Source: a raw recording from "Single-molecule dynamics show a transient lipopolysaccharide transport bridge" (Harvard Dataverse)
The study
The authors film single dye-labelled Lpt proteins, which carry LPS from the inner to the outer membrane, in bacteria (inferred to be live Escherichia coli) by TIRF, which lights only the cell side next to the coverslip.

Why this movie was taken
It is one of a series with arabinose labels 0, 1, 5, 15 and 30, so doses can be compared; this is label 5 (concentration unknown). Arabinose induces LptC(G153R), a mutant with disrupted binding to LptA. Yellow to white is labelled LptC, the inner-membrane-anchored subunit; the tag, the dye and whether the labelled copy is the mutant are not stated. Blue is one inverted phase-contrast still of the cells, taken about 34 s earlier and repeated in every frame, so it cannot show change and may be offset. The 150 frames, 0.10 s apart (0 to 15.2 s), begin a 51 s recording, with no stimulus. The 30.7 µm crop was chosen for many spots, at 0.080 µm per pixel, smoothed and background-subtracted; the brightest objects saturate, with no bleach or drift correction. Spots can vanish by bleaching, blinking or leaving the lit zone; some may be dye on the glass.

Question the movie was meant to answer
How do labelled LptC molecules move in cells with this level of LptC(G153R) induction?

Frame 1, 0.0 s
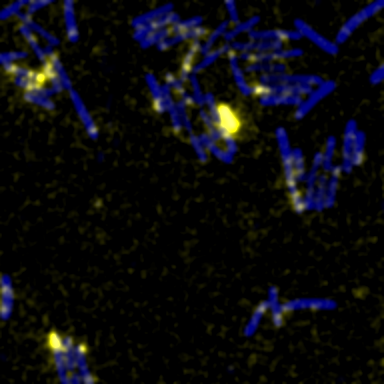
These rod-shaped bacteria, inferred to be E. coli, build an outer membrane whose surface leaflet is largely LPS, made at the inner membrane. In established work, the ABC transporter LptB2FG pulls LPS out of the inner membrane and passes it to LptC; periplasmic LptA then bridges LptC to LptD/E in the outer membrane, so ATP hydrolysis pushes LPS across. LptC joined to such a bridge should barely move, because outer-membrane proteins are tightly confined, whereas LptC without LptA should diffuse in the fluid inner membrane. Inducing LptC(G153R), which binds LptA poorly, tests that link: mutant copies probably compete for transporters or stay unbridged, though which copy carries the dye is unknown.

At the start, labelled LptC is unevenly distributed: some cells carry discrete spots, including one near the pole of a long, isolated rod, while many show little signal on their coverslip side. A few saturated patches, the largest beside a cell cluster, must hold many dyes and could be aggregates, damaged cells or debris, so they say little about single bridges. A faint spot away from any cell may be dye on glass. One frame cannot separate bridged from mobile LptC; persistence in place will be the test.

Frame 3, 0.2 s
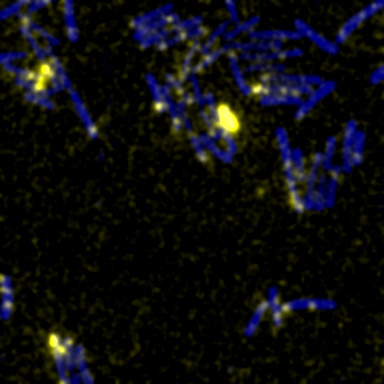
Labelled LptC seems to be a mixture at this induction level: some signal stays put while some rearranges between 0.10 s frames. The spot near the pole of the long, isolated rod and one on a rod left of the saturated patch hold their places, as bridged LptC would, although 0.2 s is too short to establish confinement and several dyes may overlap.

Elsewhere, one bright focus in the crowded left-hand cluster gives way to several, then to two main ones, and the smaller focus on the lower-left cells fades and is lost while new signal appears beside their bright patch. Inner-membrane proteins in E. coli diffuse at roughly 0.1–0.4 µm²/s (TatA and a single-helix model protein, PMC4276291), so unbridged LptC would move about 0.2–0.4 µm per frame and could contribute. Blinking, bleaching and neighbouring molecules fit too; no single path is traceable.

The faint off-cell spot dims and is missing by 0.2 s. Two frames cannot tell noise from a weak dye that flickers on the glass.

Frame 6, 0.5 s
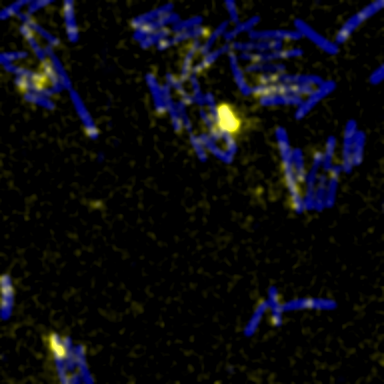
Labelled LptC still behaves as a mixture, but one apparent stationary spot now looks less secure. The spot near the pole of the long, isolated rod stays within about 0.3 µm through 0.5 s, consistent with a molecule bridged through LptA to the outer membrane, though the polar cap also limits how far a free molecule can travel. The spot on the rod left of the saturated patch, which I called stationary, instead dims and its centre shifts roughly 0.3 µm toward the nearby pole. Slow diffusion could do this, or one of several overlapping dyes could have gone dark.

The bright focus at the end of the right-hand stack of rods falls to about half its brightness within one frame at 0.3 s, as loss of some of several dyes would produce. A second focus becomes visible about 1 µm further into the stack and is still there at 0.5 s. Foci in the left-hand cluster regroup each frame and end dimmer, so exchange and dye loss remain inseparable. Flickering spots also lie away from cells, so some brief signals are probably not cellular LptC.

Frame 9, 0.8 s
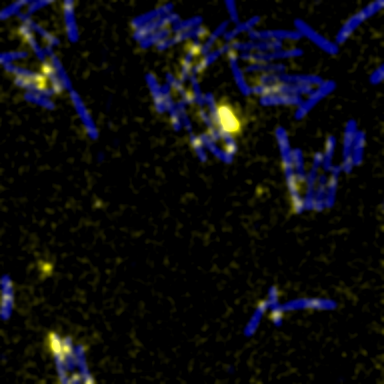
Labelled LptC in the long, isolated rod stays near its pole for about 0.7 s in all, then its focus is lost at 0.8 s. No new spot forms, yet roughly half of the rod's signal remains at 0.8 s, spread thinly along the cell. Complete bleaching or blinking would have darkened the rod, so release into fast inner-membrane diffusion is plausible, although partial dye loss among several faint copies fits too. The spot therefore gives only a minimum dwell time and cannot measure how long a bridge lasts.

LptC on the horizontal rod of the lower trio holds position through 0.7 s, then its spot shifts roughly 0.4 µm along the cell, as slow membrane diffusion or a change in overlapping dyes could produce. Below the saturated patch, broad signal on one rod becomes a compact focus by 0.8 s and another focus appears nearby, perhaps LptC slowing or entering the lit zone.

A new off-cell spot persists for two frames and a weaker one recurs in place, so some dye probably does sit on the glass: immobility alone does not prove bridging.

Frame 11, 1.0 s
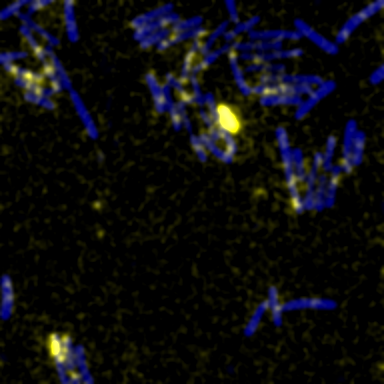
Labelled LptC again shows both behaviours. On two neighbouring rods left of the saturated patch, two foci stay within about 0.15 µm through 1.0 s while varying in brightness, and the focus inside the right-hand stack is equally still from 0.8 to 1.0 s. Such confinement fits LptC bridged through LptA, though a few frames cannot exclude slow diffusion or overlapping dyes.

Elsewhere, LptC signal is short-lived. The compact focus below the patch blurs and fades over these two frames, which weakens my suggestion that LptC had slowed there. In the lower trio, the horizontal rod's focus sharpens at 0.9 s, then nearly vanishes by 1.0 s, while the left rod's spot halves and the crossing rod's persists; bleaching or blinking is the simplest cause. Above the central cells, a round focus elongates and its signal shifts about 0.5 µm per frame, perhaps fast inner-membrane diffusion of unbridged LptC, although crowding allows different molecules to light up in turn.

The bright off-cell spot stays put for 0.8–0.9 s and then disappears, showing dye loss without any bridge release. The long, isolated rod remains dark near its pole, so its molecule has not reappeared there.

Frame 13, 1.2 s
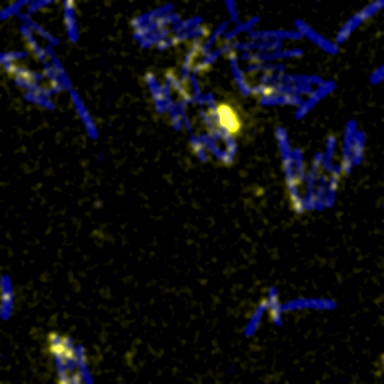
Labelled LptC still divides between briefly confined and rearranging signal. In the right-hand stack of rods, the focus that was already still at 0.8–1.0 s brightens sharply at 1.1 s and keeps its place at 1.2 s. LptC therefore did not visibly arrive and stop there; a second copy joining the site, or a dye emitting more strongly, explains the brightening, and LptA bridging could hold it. LptC also appears at the upper pole of a rod left of the saturated patch and stays for both frames.

Of the two foci on neighbouring rods that I took as confined, the lower dims almost away without moving. The upper blurs at 1.1 s and is about 0.3 µm nearer mid-cell at 1.2 s, more like slow inner-membrane diffusion than a bridge.

The crossing rod of the lower trio carries LptC at two sites about 1.1 µm apart in both frames, with the brighter one changing. Two molecules with fluctuating signal fit better than one protein making so long a step. The left-hand cluster's foci dim together, probably through dye loss or exit from the lit zone.

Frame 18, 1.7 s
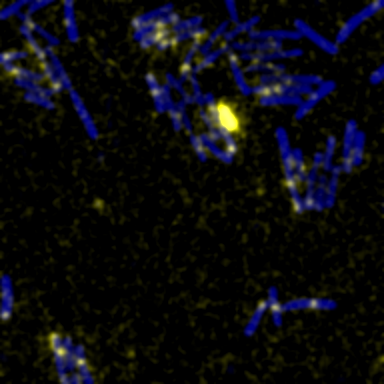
Labelled LptC remains a mixture, and the polar case now looks more persistent. On the rod left of the saturated patch, the spot at the upper pole recurs in place from 1.1 to 1.7 s while its brightness fluctuates. LptA-bridged LptC would do this, but so would overlapping or successive molecules within the polar cap. Further down the same rod, another focus steps 0.3–0.4 µm per frame toward that pole, about 1 µm in all from 1.1 to 1.4 s, and then stops advancing. Unbridged LptC diffusing in the inner membrane would look like this.

In the right-hand stack, the compact focus keeps its place within about 0.2 µm through 1.7 s, while other foci light 0.7–0.9 µm to either side. LptC is held, or replaced, at that one site beside copies that move or blink.

On the short rod at the left edge, a mid-cell spot disappears after 1.3 s and signal appears at the lower pole, about 1.5 µm away, by 1.6 s. One molecule would have to move unusually fast, so two are likelier.

The lower-left bright patch dims nearly in place, as dye loss would cause. An off-cell spot brightens and fades repeatedly without moving, so flicker alone does not indicate LptC unbinding.

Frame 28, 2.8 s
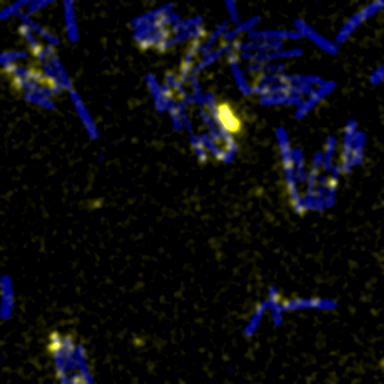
Labelled LptC now gives its longest confinements so far, several at once. At the upper pole of the rod left of the saturated patch, it persists with fluctuating brightness to 2.6 s, about 1.5 s after it appeared, then is gone by 2.8 s. On the neighbouring rod, the focus that nearly faded at 1.2 s has recovered at its old site and stays within roughly 0.3 µm to 2.4 s, about 1.7 s since 0.7 s, so its dimming was flicker. A focus in the left-hand cluster also holds within roughly 0.3 µm from 1.9 to 2.6 s. Free inner-membrane LptC would probably spread further in that time, so LptA bridging gains support; replacement by neighbouring copies remains possible.

In the horizontal rod of the lower trio, LptC sits at two sites about 1.5 µm apart, each within roughly 0.25 µm from 2.0 to 2.7 s. Two separately held molecules explain this well. On the crossing rod, by contrast, a focus creeps about 0.7 µm along the cell from 1.8 to 2.7 s, as slowly diffusing LptC could.

The lower-left patch rebrightens, so its earlier dimming was not simply permanent dye loss.

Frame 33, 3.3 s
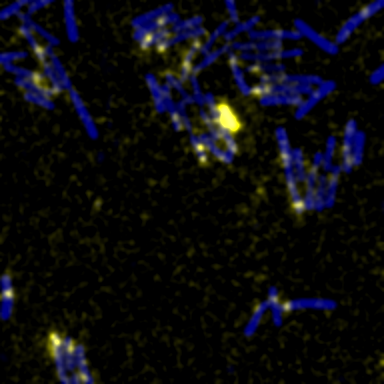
Labelled LptC keeps exchanging between compact foci and diffuse signal, with no shift of the whole population. On the horizontal rod of the lower trio, the two mid-rod foci fade by 3.0 s, whereas a focus near the junction pole stays within about 0.2 µm to 3.3 s. That site has been lit since about 2.3 s, so LptC holds there for roughly 1 s and no mobile copy is seen arriving. An LptA bridge or confinement by the pole would look similar.

Below and left of the saturated patch, LptC foci brighten and dim at two recurring sites about 0.9 µm apart, and both are visible at 3.3 s. Two molecules with fluctuating signal fit better than one shuttling copy. A mid-cell focus on the short left-edge rod emerges by 3.0 s and remains at 3.3 s, so LptC can become detectable in a cell that was nearly dark.

In the V-shaped cluster, the bright focus on the inner rods fades by 3.0 s without a traceable departure. Bleaching, blinking and rapid release remain indistinguishable.

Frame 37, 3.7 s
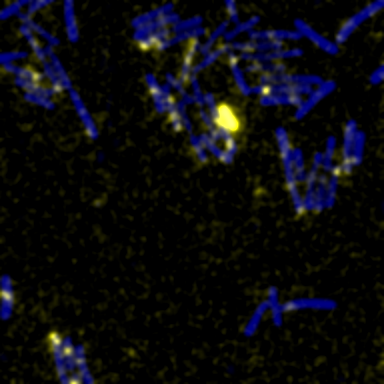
Labelled LptC still mixes brief confinement with redistribution, and most confinements here last about a second or less. On the short left-edge rod, the mid-cell focus stays within roughly 0.3 µm through 3.7 s, about 0.7 s since it emerged. With no pole there to hold it, this favours LptA-bridged LptC more than polar foci do, although its blurred outline permits slow or multiple molecules.

On the horizontal rod of the lower trio, the focus near the junction pole weakens from 3.5 s and is a faint streak along the cell by 3.7 s. Release from a bridge could do this, but fading against other mobile copies would too. The two foci below and left of the saturated patch fade almost in place, more like dye loss than departure.

In the right-hand stack, LptC brightens at 3.6–3.7 s into a sharp focus at the site that held signal from 0.3 to 1.9 s. The same place is thus being used again, or a dye there has recovered, so fresh slowing at a random spot is unlikely.

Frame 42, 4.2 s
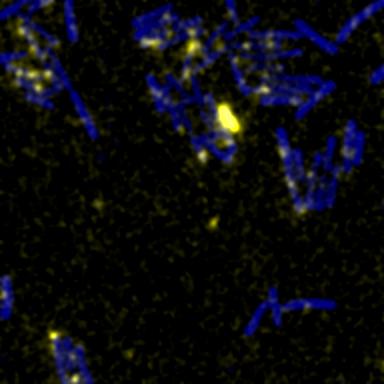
Labelled LptC shows one of its steadier confinements here, while most nearby signal is rearranging. In the right-hand stack of rods, the recurring focus keeps its centre within about 0.2 µm from 3.7 to 4.1 s, then dims by 4.2 s. A second focus about 0.9 µm away, across a neighbouring rod, is clear only around 4.0 s, so it is probably another molecule. LptA bridging explains the steady focus well, but repeated use of one place also allows successive copies or a dye on the glass beneath the cell.

LptC in the long, isolated rod reappears near the pole by 3.7 s and is bright at 3.9 s. Its signal then spreads toward the cluster and is faint about 1 µm along the cell by 4.2 s. A mobile, unbridged copy could do this, although two sites lit at 4.0 s allow a second molecule.

LptC on the short left-edge rod blurs and fades by 4.2 s, ending about 1 s of confinement without a visible departure. At one of the two recurring sites below and left of the saturated patch, signal returns from 3.9 s and stays put. A new off-cell spot also holds still from 3.9 s, again warning against equating immobility with bridging.

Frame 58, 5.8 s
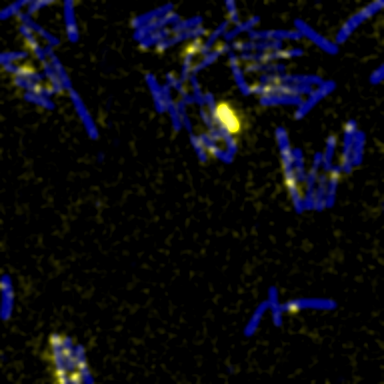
Labelled LptC keeps redistributing without a population-wide switch to either the mobile or the confined state. On the outer left rod of the V-shaped cluster, the mid-rod focus brightens by 5.5 s and stays within about 0.2 µm at 5.8 s. Signal has marked this site in most frames since the start, so LptC is held or repeatedly replaced there; no mobile copy is seen arriving. LptA bridging away from the poles would do this, but so could several copies, or dye on the glass.

Above the central cells, LptC signal persists within roughly 0.5 µm throughout, blurring and resharpening, so several copies sharing that crowded site is likelier than one long-lived bridge. The lower-left cells gain several foci along their rods; LptC may be entering the lit zone or dark dyes recovering.

The horizontal rod of the lower trio shows a brief mid-rod spot at 4.4–4.7 s, goes dark, then regains a focus by 5.7 s about 0.6 µm from the place near its junction pole where LptC was held earlier. The nearby pole may help confine it, and this is probably another molecule. One off-cell spot also returns in place, consistent with blinking dye on the glass.

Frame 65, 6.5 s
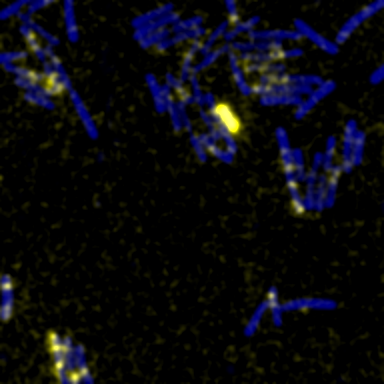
Labelled LptC rearranges within tenths of a second in several cells, but not at every site. On the outer left rod of the V-shaped cluster, the mid-rod focus dims at 5.9 s and then recovers, staying within about 0.2 µm through 6.5 s. This favours LptC held at one place over a brief stop by a mobile copy. Signal builds at the lower pole, about 2 µm away, by 6.5 s while the mid-rod focus is still lit, so separate molecules occupy the two sites.

LptC on the horizontal rod of the lower trio spreads from near its junction pole into two foci by 6.2 s, as mobile or blinking copies would, and is nearly gone by 6.5 s. The crossing rod lights up then; separate cells do not share an inner membrane, so this is a different molecule.

The focus above the central cells disperses after 5.9 s, through release, diffusion or dye loss. In contrast, LptC at the upper end of the lower-left cells stays bright within roughly 0.4 µm throughout, but several copies probably overlap there, so it cannot be read as one bridge.

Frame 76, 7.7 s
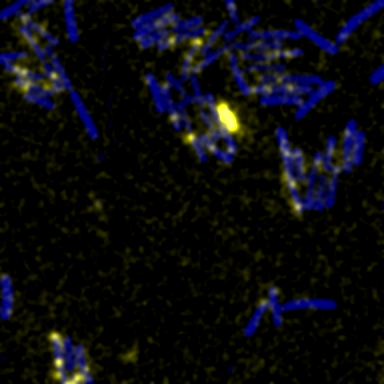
Labelled LptC now gives several confinements side by side, while other copies keep redistributing. Above the central cells, signal re-forms near a rod end by 6.9 s and stays within about 0.15 µm to 7.7 s. LptA-bridged LptC would stay this still. In the right-hand stack, the long-marked site is bright from 6.9 to 7.5 s, then falls to about half in one step at 7.7 s and remains lit in place. Loss of one of at least two dyes at a shared site explains that step better than release of a bridge, because nothing is seen leaving and a focus stays behind.

On the rod below and left of the saturated patch, signal at the lower pole at 6.9 s is succeeded by a focus near the upper end, about 1.6 µm away, which brightens and stays within roughly 0.3 µm through 7.7 s. Both sites are visible at 7.1 s, so two molecules fit better than one shuttling copy.

LptC on the short left-edge rod fades at both poles, and the left-hand cluster's bright focus breaks into weaker ones.

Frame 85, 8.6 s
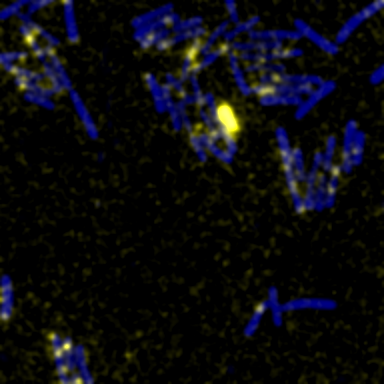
Labelled LptC now occupies three places within one apparent cell, the outer left rod of the V-shaped cluster. Signal at its lower pole persists through 8.6 s. The mid-rod site about 2 µm away, lit in most frames since the start, stays within roughly 0.3 µm from 8.0 to 8.4 s before weakening, and a third focus nearer the upper pole is equally still from 8.0 to 8.5 s. All three are lit together, so several molecules are held at once, as LptA bridges would do. The two sites clear of the poles are the better evidence, because a polar cap can hold mobile copies too.

Above the central cells, the confined focus lasts to 7.8 s, about 1 s in all, then fades by 8.0 s without a visible departure. The streak that builds along the rod by 8.6 s comes too late to be tied to it as a released molecule.

LptC on the short left-edge rod appears near mid-cell by 8.0 s, stays within about 0.3 µm to 8.4 s, and by 8.6 s lies at the lower pole about 2 µm away, too far for one copy to be likely. In the lower trio, signal disappears from the crossing rod and later appears on the left rod, so different molecules are involved.

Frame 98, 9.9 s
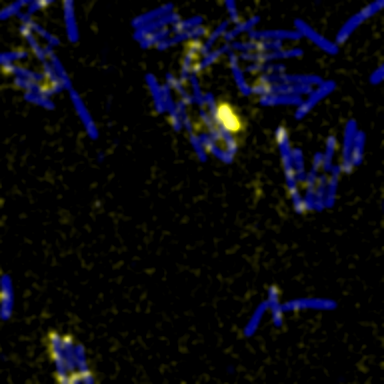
Labelled LptC now occupies both ends of the outer left rod of the V-shaped cluster, while its most persistent mid-rod site goes dark. Signal emerges at the upper pole by 8.8–9.0 s as the focus about 1.2 µm below it is lost, and then stays within about 0.3 µm through 9.9 s. One molecule could have moved there only unusually fast, so a different copy is likelier. With both poles lit about 6 µm apart, those are different molecules. LptA bridging could hold the upper one for about 1 s, but the polar cap or overlapping copies could too. The mid-rod site, marked in most frames since the start, is last seen there near 9.6 s. Dye loss would end it in place, though weaker signal nearby permits departure.

In the right-hand stack, the long-marked site stays lit through 9.5 s, when brighter signal builds about 0.8 µm away and is strongest at 9.6 s, then fades by 9.9 s. A second, transient copy beside a held one fits.

LptC in the lower trio disappears from the left rod by 8.8 s and later lights the crossing rod, again separate molecules. Two off-cell spots recur in place, so blinking dye remains a concern.

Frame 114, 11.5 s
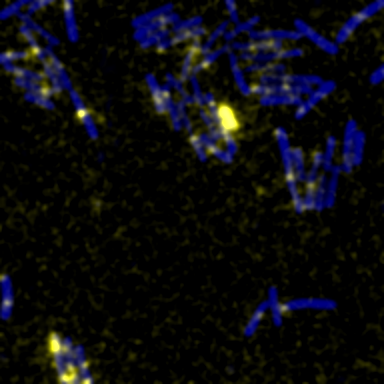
Labelled LptC in the long, isolated rod shows its clearest movement: two copies seem to meet. One focus appears near the free pole by 10.1–10.2 s and shifts steadily along the cell toward the cluster, about 1.1 µm by 10.7 s. A second is visible ahead of it from 10.3 s, about 1.3 µm away at 10.4 s. The foci merge into a short streak at 10.7 s and then one bright spot that stays within about 0.3 µm from 11.0 to 11.5 s. The rod's total signal rises to about twice that of the first focus alone, so the final spot probably holds two dyes, not one molecule whose light has concentrated. The travel fits unbridged LptC diffusing in the inner membrane. The later stillness, away from the pole and other cells, could be capture by LptA, but two overlapping copies may mask each other's movements.

On the V-shaped cluster's outer left rod, upper-pole LptC holds to 10.4 s, about 1.5 s in all, then largely fades by 10.7 s without a visible departure. The left-hand cluster's focus flares at 10.4 and 11.2 s at nearly one site, so flicker still limits dwell times.

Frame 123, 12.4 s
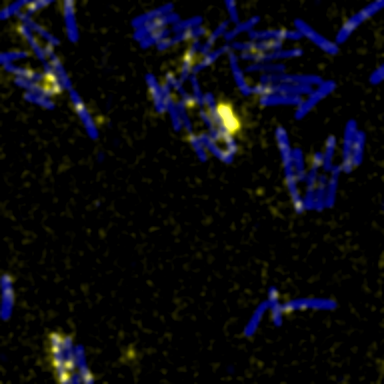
Labelled LptC in the long, isolated rod does not stay confined. The sharp focus dims from 11.6 s and its centre moves about 0.3 µm toward the free pole by 11.9 s. At 12.0 s two foci lie about 1 µm apart, and by 12.4 s only the one nearer the cluster is clear, about 0.6 µm from the earlier hold. The rod's total signal falls to roughly two-thirds, so two copies that overlapped have probably separated and one has dimmed or been lost. Release from an LptA bridge is possible for either, but separation of mobile copies fits as well. The bright hold lasted well under a second.

On the V-shaped cluster's outer left rod, a mid-rod focus dims after 12.1 s as lower-pole signal brightens roughly 2 µm away, too far for one inner-membrane protein in a frame. Upper-end LptC in the lower-left cells weakens by 12.3 s, through dye loss or flicker.

An off-cell spot beside the isolated rod holds its place from 11.2 s, consistent with dye on the glass.

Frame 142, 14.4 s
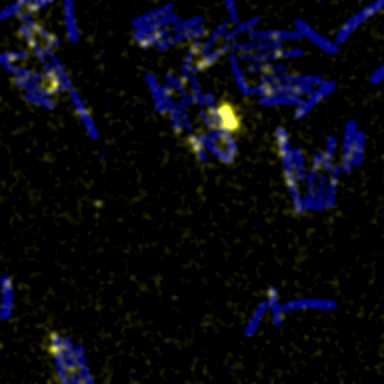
Labelled LptC on the V-shaped cluster's outer left rod again behaves as several molecules. Lower-pole signal dims at 12.8 s, returns at 13.1 s and fades by 13.5 s, while a focus about 2.7 µm away is already visible at 13.1 s. The two overlap in time, so they are different copies. The focus, clear of the poles, stays within roughly 0.3 µm from 13.2 to 14.1 s, about 0.9 s, then weakens and is about 0.5 µm nearer the lower pole by 14.4 s while upper-end signal builds. LptA bridging followed by release could do this, as could slow diffusion or a neighbouring dye.

LptC in the long, isolated rod keeps moving: its dim focus shifts about 0.6 µm further toward the cluster from 12.4 to 13.0 s, then is lost by 13.4 s. Signal returns by 13.7 s about 0.8 µm toward the free pole, is bright at 14.0 s, vanishes at 14.2 s and is dim again at 14.4 s. The drift fits an unbridged copy; the return is probably another molecule or a recovered dye.

Above the central cells, a focus gives way to a streak along an oblique rod, as unbridged LptC could produce.

The lower-left cells lose most foci but keep some upper-end signal, which brightens again at 13.0 s.

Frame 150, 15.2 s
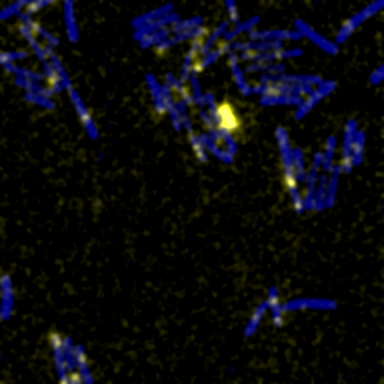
Labelled LptC ends this excerpt as it began, mixing confinement with redistribution. In the long, isolated rod, two foci 0.8–0.9 µm apart are lit together at 14.7 s and again at 15.1 s, so at least two molecules are present. The one nearer the free pole stays within roughly 0.3 µm from 14.7 to 15.2 s. LptA bridging could hold it there, but after near-darkness it may be another molecule or a recovered dye.

On the V-shaped cluster's outer left rod, LptC brightens at the lower pole by 14.7 s and remains there, while the mid-rod site lit until 9.6 s is lit again and sharpens by 15.2 s. Both are lit together, so they are different molecules. A focus within the lower-left cells also holds from 14.7 s.

At this induction level, many apparent confinements last tenths of a second to about 1.5 s, but two sites outlast them: the V-cluster mid-rod site, lit in most frames to 9.6 s, and the right-hand stack site, lit in about 86% of frames to 15.0 s. Long-lived LptA bridges could do this, but so could successive copies or dye on the glass, since one off-cell spot lasts as long. LptC(G153R)'s effect on bridging remains unresolved.

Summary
In established work, LptB2FG extracts LPS from the inner membrane and passes it through LptC to LptA, which bridges to LptD/E in the outer membrane. Bridged LptC should be nearly still, while unbridged LptC should diffuse. Throughout 0–15.2 s, labelled LptC mixed confinement with redistribution, with no visible population-wide switch. Many foci held within about 0.15–0.3 µm for tenths of a second to roughly 1.7 s, for example at a rod pole left of the saturated patch (1.1–2.6 s) and above the central cells (6.9–7.8 s). Two cellular sites lasted far longer: mid-rod on the V-shaped cluster's outer left rod (most frames to 9.6 s, and again at the end) and near a rod end in the right-hand stack (about 86% of frames, 0.3–15.0 s). In the long, isolated rod, two foci converged at 10.3–10.7 s, overlapped at 11.0–11.5 s and were apart again at 12.0 s. An off-cell spot persisted and flickered throughout, so stillness alone does not prove bridging.

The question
Partly. At this induction level, labelled LptC appears both confined and mobile. Confinement away from poles is best supported on the V-shaped cluster's outer left rod, where two such sites were held together at 8.0–8.4 s. Mobility is best supported by foci that shifted along cells: about 1 µm on a rod left of the saturated patch (1.1–1.4 s), and about 1.1 µm (10.1–10.7 s) and 0.6 µm (12.4–13.0 s) in the isolated rod. Confinement is not specific to an LptA bridge: the inner-membrane protein TonB stays within about 0.27 µm even without ligand (PMC5147803). The movie gives no reliable diffusion coefficient, mobile fraction or bridge lifetime, because crowding, blinking and bleaching interrupt tracks. It also cannot show that LptC(G153R) caused the mobility: the labelled copy's identity is unstated. Coarse persistence of cellular signal in one or two companion fields at dose labels 0, 1 and 15 showed no consistent dose trend, but that check is too insensitive to exclude an effect.

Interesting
1. LptC signal persists at one mid-rod and one near-pole site for 9–15 s. Long-lived bridges or preferred assembly sites are possible, but successive copies or dye under the cell fit too. That the sites persist is clear; the cause has low confidence. In the stack, brightness halved in one step at 7.7 s while the focus stayed, pointing to more than one dye. Sparse labelling with an LptD marker, and cells lacking the tag, would test this.

2. Some upper-right rods stay almost dark throughout, while other cells light repeatedly. Labelling, expression or contact with the lit zone could differ between cells. The difference is clear, its cause is not. A total-protein stain and an arabinose-promoter reporter in the same cells would separate these causes.

3. Two LptC foci in the isolated rod seem to meet, stay together for about half a second and part (10.3–12.0 s), with total signal roughly doubling. Chance overlap is the simplest reading; a shared holding site is possible. Confidence in two dyes is moderate, in a shared site low. Two-colour tracking of sparsely labelled LptC, with and without LptA depletion, would test this.

